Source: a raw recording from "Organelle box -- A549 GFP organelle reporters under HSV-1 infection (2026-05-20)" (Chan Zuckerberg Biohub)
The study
Live A549 human lung adenocarcinoma cells, each well carrying one GFP-tagged organelle marker, were left uninfected or given mCherry-tagged herpes simplex virus 1 (HSV-1) at MOI 3, and imaged on a spinning-disk confocal.

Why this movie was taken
It is one of 16 infected fields in well C3 with the COG8 marker; 9 uninfected fields in well D3 are the control. The collection follows organelles with and without infection. Nobody chose this field for what it shows, and it may be uneventful. Top left: GFP-COG8 (Golgi marker), a maximum projection that may not span the whole cell depth. Top right: label-free phase reconstructed from brightfield, one plane. Bottom left: the virus's mCherry, which fills infected cells, one plane. Bottom right: Hoechst (DNA), one plane. All panels show the same field. 0.349 µm per pixel. Only 8 frames, at 0, 3, 6, 9, 12, 15, 18 and 21 h after virus was added; cells can move, divide or detach unseen between frames. Contrast is fixed, gamma 0.7; the brightest parts can saturate. Bleaching, drift and focus are uncorrected. Fields of a well may overlap and are not independent replicates.

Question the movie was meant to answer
Do the GFP-COG8 signal, cell shape, nuclear DNA stain and viral mCherry change over 21 h after virus addition, and if so when and in which cells?

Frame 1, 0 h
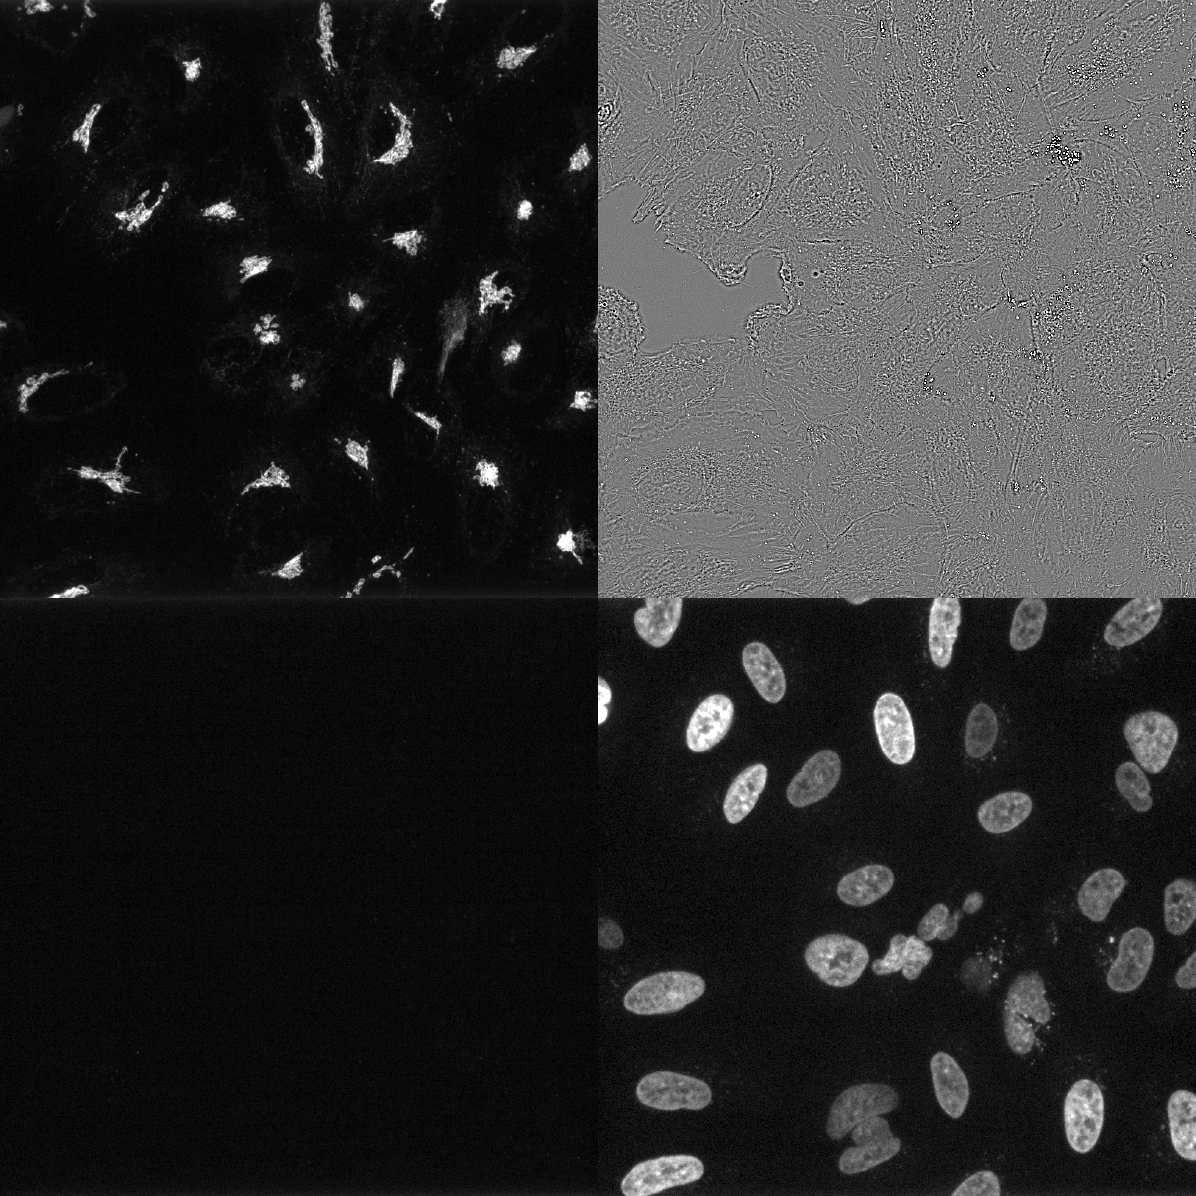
These A549 lung carcinoma cells are still in their pre-expression state: virus has only just been added, and mCherry is at background everywhere, as expected before incoming genomes have been transcribed and translated. This does not show which cells have taken up virus.

COG8 belongs to the COG complex, which tethers vesicles recycling enzymes between Golgi cisternae. GFP-COG8 therefore marks a working Golgi, normally held beside the nucleus by microtubules. Here most cells have one compact or ribbon-like Golgi, some curving along the nuclear edge, with faint signal elsewhere consistent with a cytosolic pool.

The cells are flat and spread, forming a nearly continuous sheet with one open gap bordered by ruffled edges. Most nuclei are smooth ovals with textured chromatin and dark areas that are probably nucleoli. A few central nuclei are lobed or accompanied by small DNA bodies; these irregularities predate any viral effect and should not later be credited to infection.

In other work, HSV-1 replicates its DNA in the nucleus, displaces host chromatin, disperses the Golgi and acquires its final envelope from trans-Golgi or endosomal membranes. The experiment asks whether, when and in which cells viral expression accompanies changes in Golgi, nucleus and shape.

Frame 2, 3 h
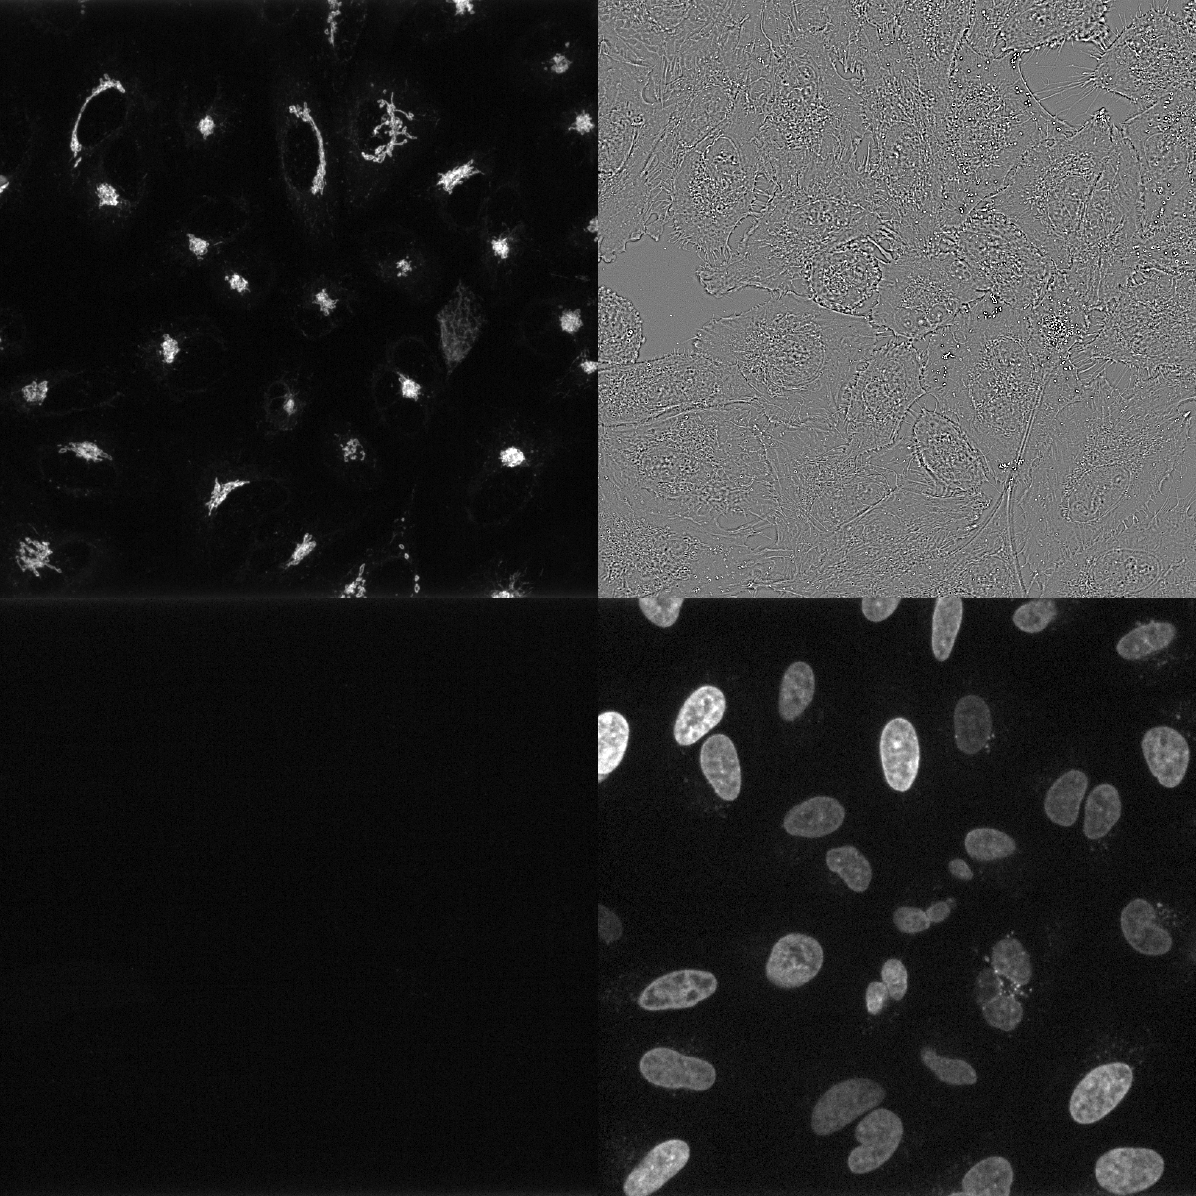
Viral expression has just begun in one cell. The elongated lower-left cell carries faint, diffuse mCherry about a quarter above background, while no other cell is clearly above it. In other work the viral regulator ICP4 already forms nuclear foci by 2 h (PMC6832731), so a signal this early is plausible; the dark majority may still be infected, because mCherry must be made and mature. The same cell's nucleus has larger chromatin-poor areas than its neighbours', so early viral replication compartments are the likelier cause there, although focus could contribute.

Golgi shape is preserved, but the Golgi dims: total COG8 signal falls by about a quarter, while uninfected fields hold theirs, so bleaching alone is unlikely. Hoechst fades too, so a shift of imaging depth remains possible. COG8 mostly stays in compact juxtanuclear bodies or ribbons curving along nuclei; one ribbon in the upper part of the sheet has opened into branches, probably ordinary remodelling. The cell with diffuse, mesh-like COG8 already looked that way at 0 h.

The sheet is motile. Cells have advanced into part of the original gap, while others have pulled apart at the upper right, leaving thin strands that look like retraction fibres. The central small and lobed nuclei persist as separate or touching bodies.

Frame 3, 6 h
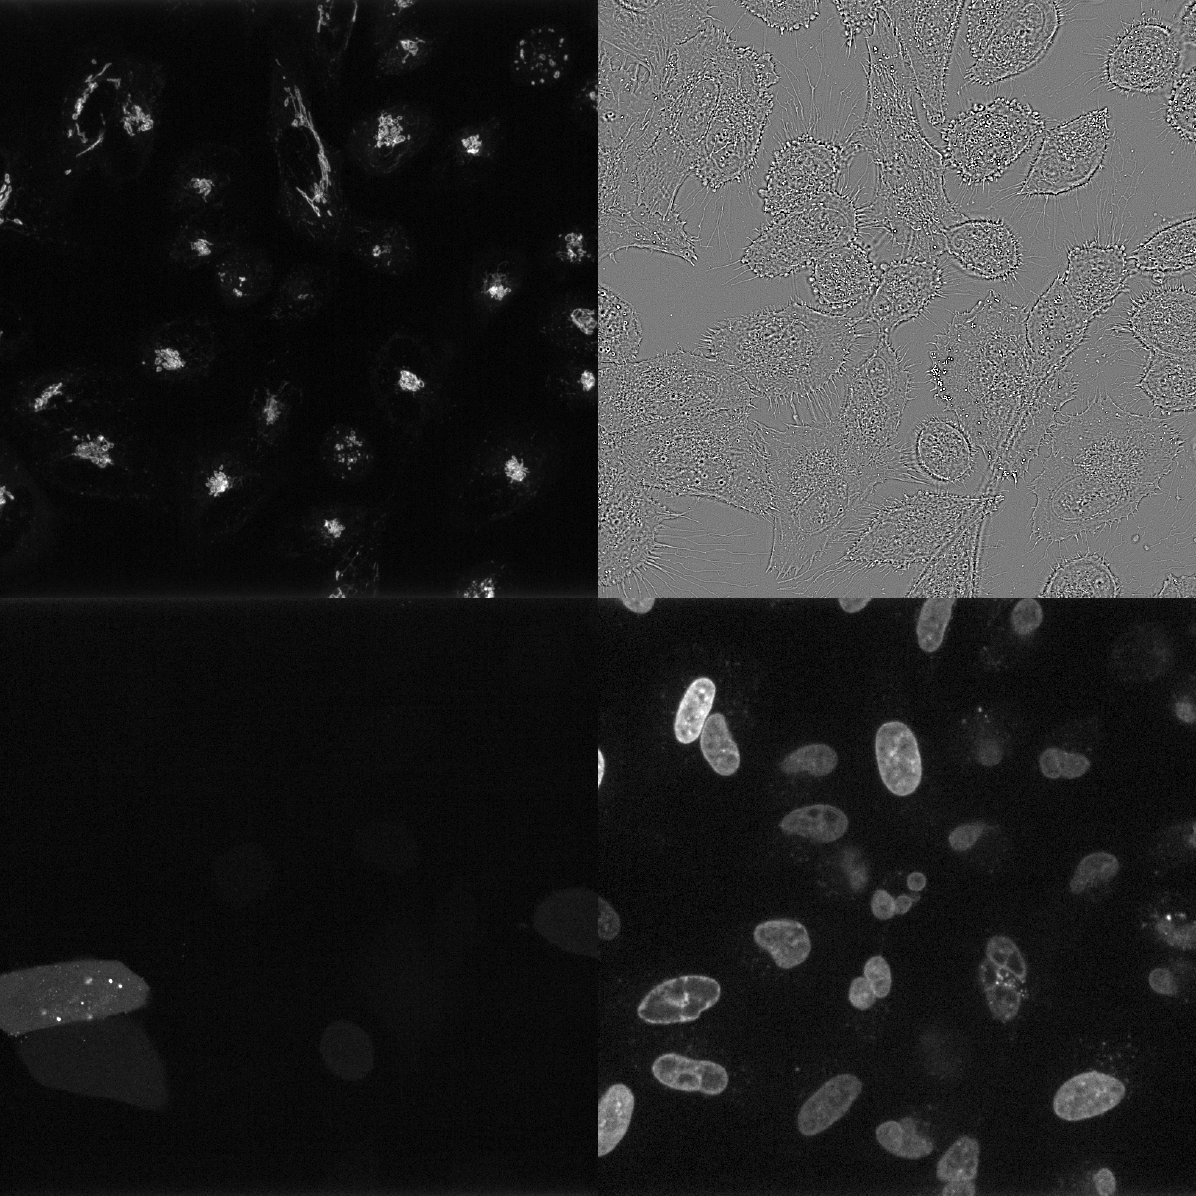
Viral gene expression has become obvious, but unevenly. The first lower-left expresser is now clearly mCherry-positive, with bright puncta; its neighbour below is weaker, and at least eight others are faint, including the rounded cell near the lower centre. The first expresser's DNA is now pushed into a thin rim and central strands, its neighbour's nucleus has new cavities, and so do the nuclear lobes of the large central-right cell, whose mCherry is barely above background. This fits growing viral replication compartments, so the first expresser's 3 h nuclear change was probably an early viral effect.

These cells keep their COG8 near the nucleus, so here nuclear remodelling precedes full Golgi dispersal. The clearest Golgi fragments appear instead in rounded cells at the lower centre and upper right. Both are mCherry-positive, the upper-right one only just, which favours early infection as the cause. Two long ribbons elsewhere have loosened into threads. COG8 signal is down to about half its starting total.

The sheet has broken up: cells contract and separate, leaving retraction fibres, and bare substrate rises from about 2% to 13% of the field. Many contracting cells lack visible mCherry. Uninfected fields stay confluent at this time, so the contraction goes with virus exposure, though an effect of the inoculum itself is not excluded. Rounding may also lift some faint nuclei out of the Hoechst plane.

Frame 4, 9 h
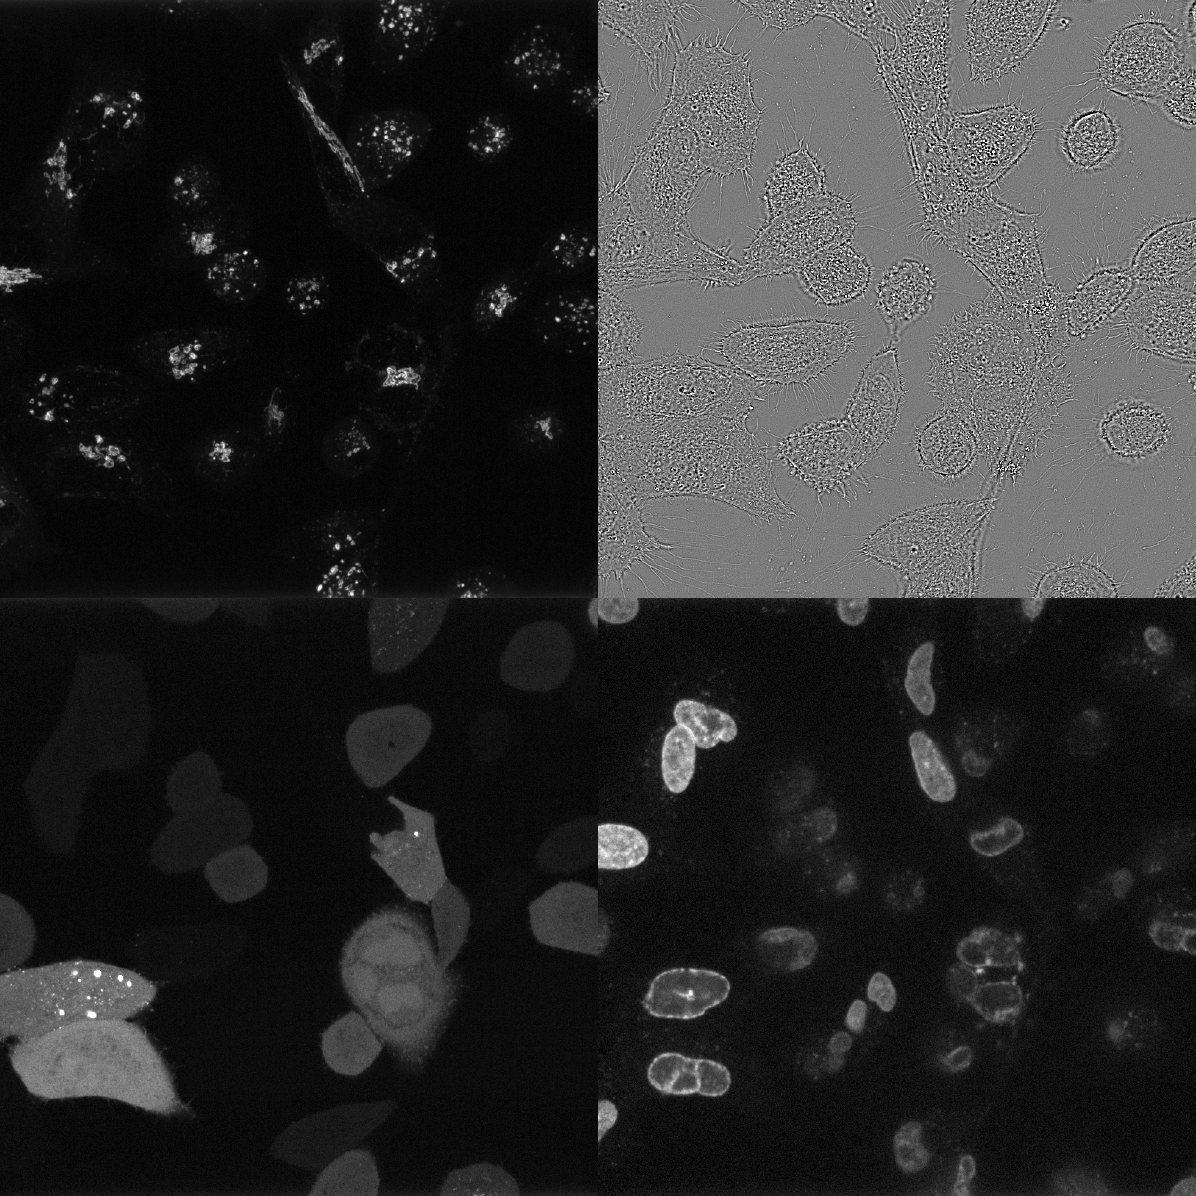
Viral expression has spread from a few cells to most of the field, in staggered fashion. The lower-left neighbour, weak at 6 h, now has stronger diffuse mCherry than the first expresser, whose bright cytoplasmic puncta have grown and multiplied; these could be protein aggregates or lysosomal mCherry.

The Golgi is now breaking up widely. COG8 has gone from compact bodies to scattered puncta in many cells, including the first expresser, probably as ribbon links and microtubule anchoring fail; in other work the viral protein ICP0 dismantles microtubules (PMC2882321). The rounded upper-right cell with Golgi fragments, barely positive at 6 h, is now plainly so, which supports infection as the cause there. Two long ribbons survive in cells whose mCherry is still at background, yet the large central-right cell keeps a compact Golgi despite strong expression, so fragmentation does not track reporter level closely.

That cell's nuclear lobes, cavitated at 6 h, are now swollen, DNA-rimmed and mCherry-rich, consistent with expanding replication compartments. The two lower-left nuclei enlarge as they hollow, by about a fifth or more since 6 h. Contraction continues, leaving about a quarter of the field bare, and further rounding leaves more nuclei faint, partly through focus.

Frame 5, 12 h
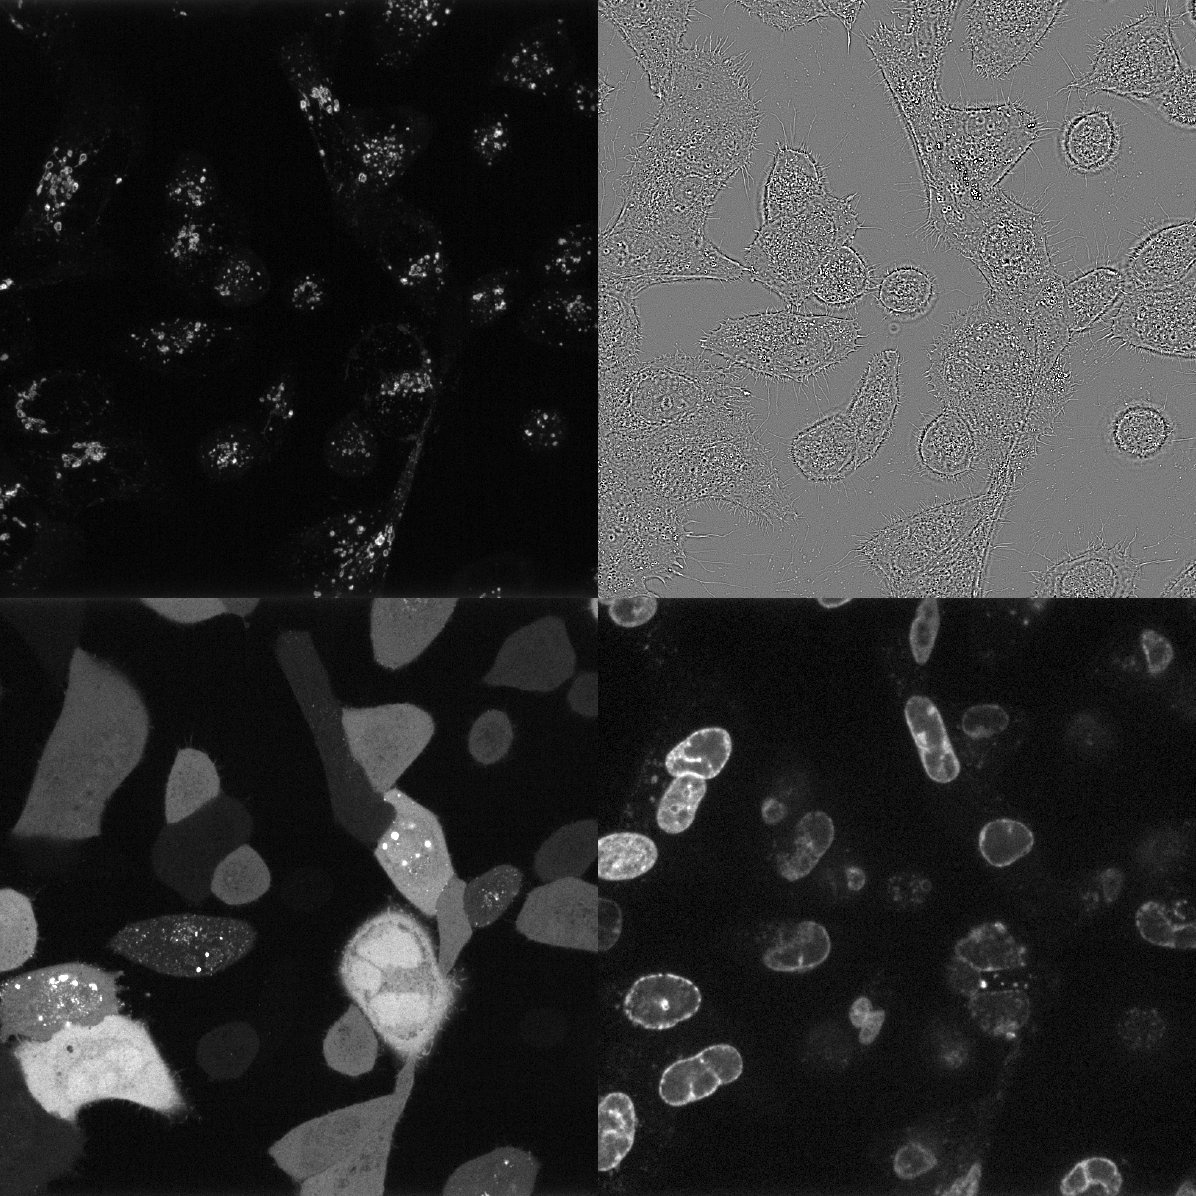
Infection is now deepening in the early expressers while slower cells catch up. The upper-centre spindle cell, which at 9 h had a long ribbon and no mCherry above background, turns weakly positive. Its ribbon has collapsed into clumps and puncta, and its smooth nucleus has become DNA-rimmed and partitioned, as expanding replication compartments would make it. So both organelles can be remodelled while the reporter is still dim. The upper-left cell follows the same course, with more mCherry, hollowed nuclei and COG8 in ring-like bodies, probably swollen Golgi remnants.

The large central-right cell brightens strongly, especially in its nuclear lobes, and its Golgi finally loosens, so compactness only delayed dispersal there. The first expresser's diffuse mCherry now rises only slightly, while its neighbour's nearly doubles, but its puncta cluster. Its chromatin rim has broken into beads; in other work late HSV-1 infection opens low-density gaps in the marginal chromatin (PMC5378911), though one optical plane cannot show channels. A spindle cell above it gains puncta over weak diffuse signal, favouring sequestration or lysosomal capture over simple expression level.

Rounding is no longer general: several cells stay spread or flatten. The round lower-right cell's COG8 scatters as its mCherry first rises just above background, so early infection is the likelier cause there. A round central cell is likewise faintly positive.

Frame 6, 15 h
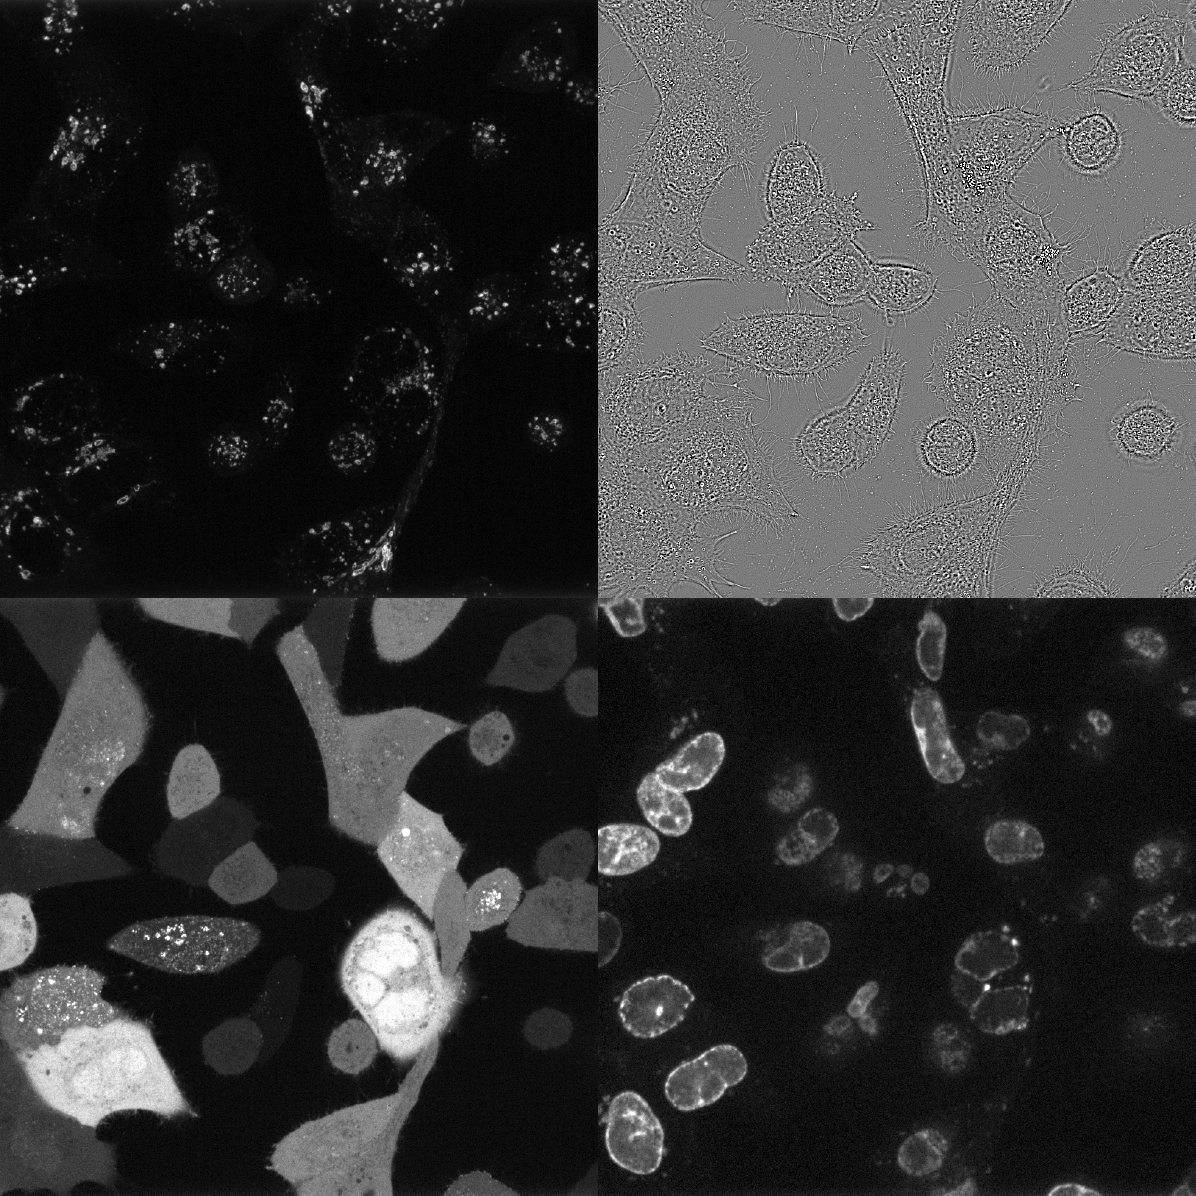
Reporter expression has now reached nearly every cell, including late starters. The round lower-right cell, barely positive when its COG8 scattered at 12 h, is now clearly so, which supports early infection over stress there. A central cell that was round and faint at 12 h has flattened and brightened, so rounding can reverse.

The upper-centre spindle cell and its triangular neighbour, sharply different in mCherry at 12 h, now share nearly uniform signal with no visible mCherry border between them. Fusion and mixing of cytoplasm, which HSV-1 glycoproteins can cause, would be expected to dim the brighter cell unless new synthesis made up the loss. Instead its signal rises by about a quarter while the dimmer cell's rises about fivefold, and their COG8 clusters stay separate. The dimmer cell has therefore probably caught up independently.

mCherry puncta are dynamic: the first expresser's largest ones shrink while their number stays about the same, and others grow or appear elsewhere, including in the upper-left cell. This fits poorly with simple irreversible aggregation, although puncta can also move out of the single plane.

In the large central-right cell, mCherry keeps rising and COG8 now encircles the swollen nuclear lobes as fragments. Golgi dispersal remains uneven: the bright lower-left cell keeps elongated juxtanuclear clumps despite strong expression.

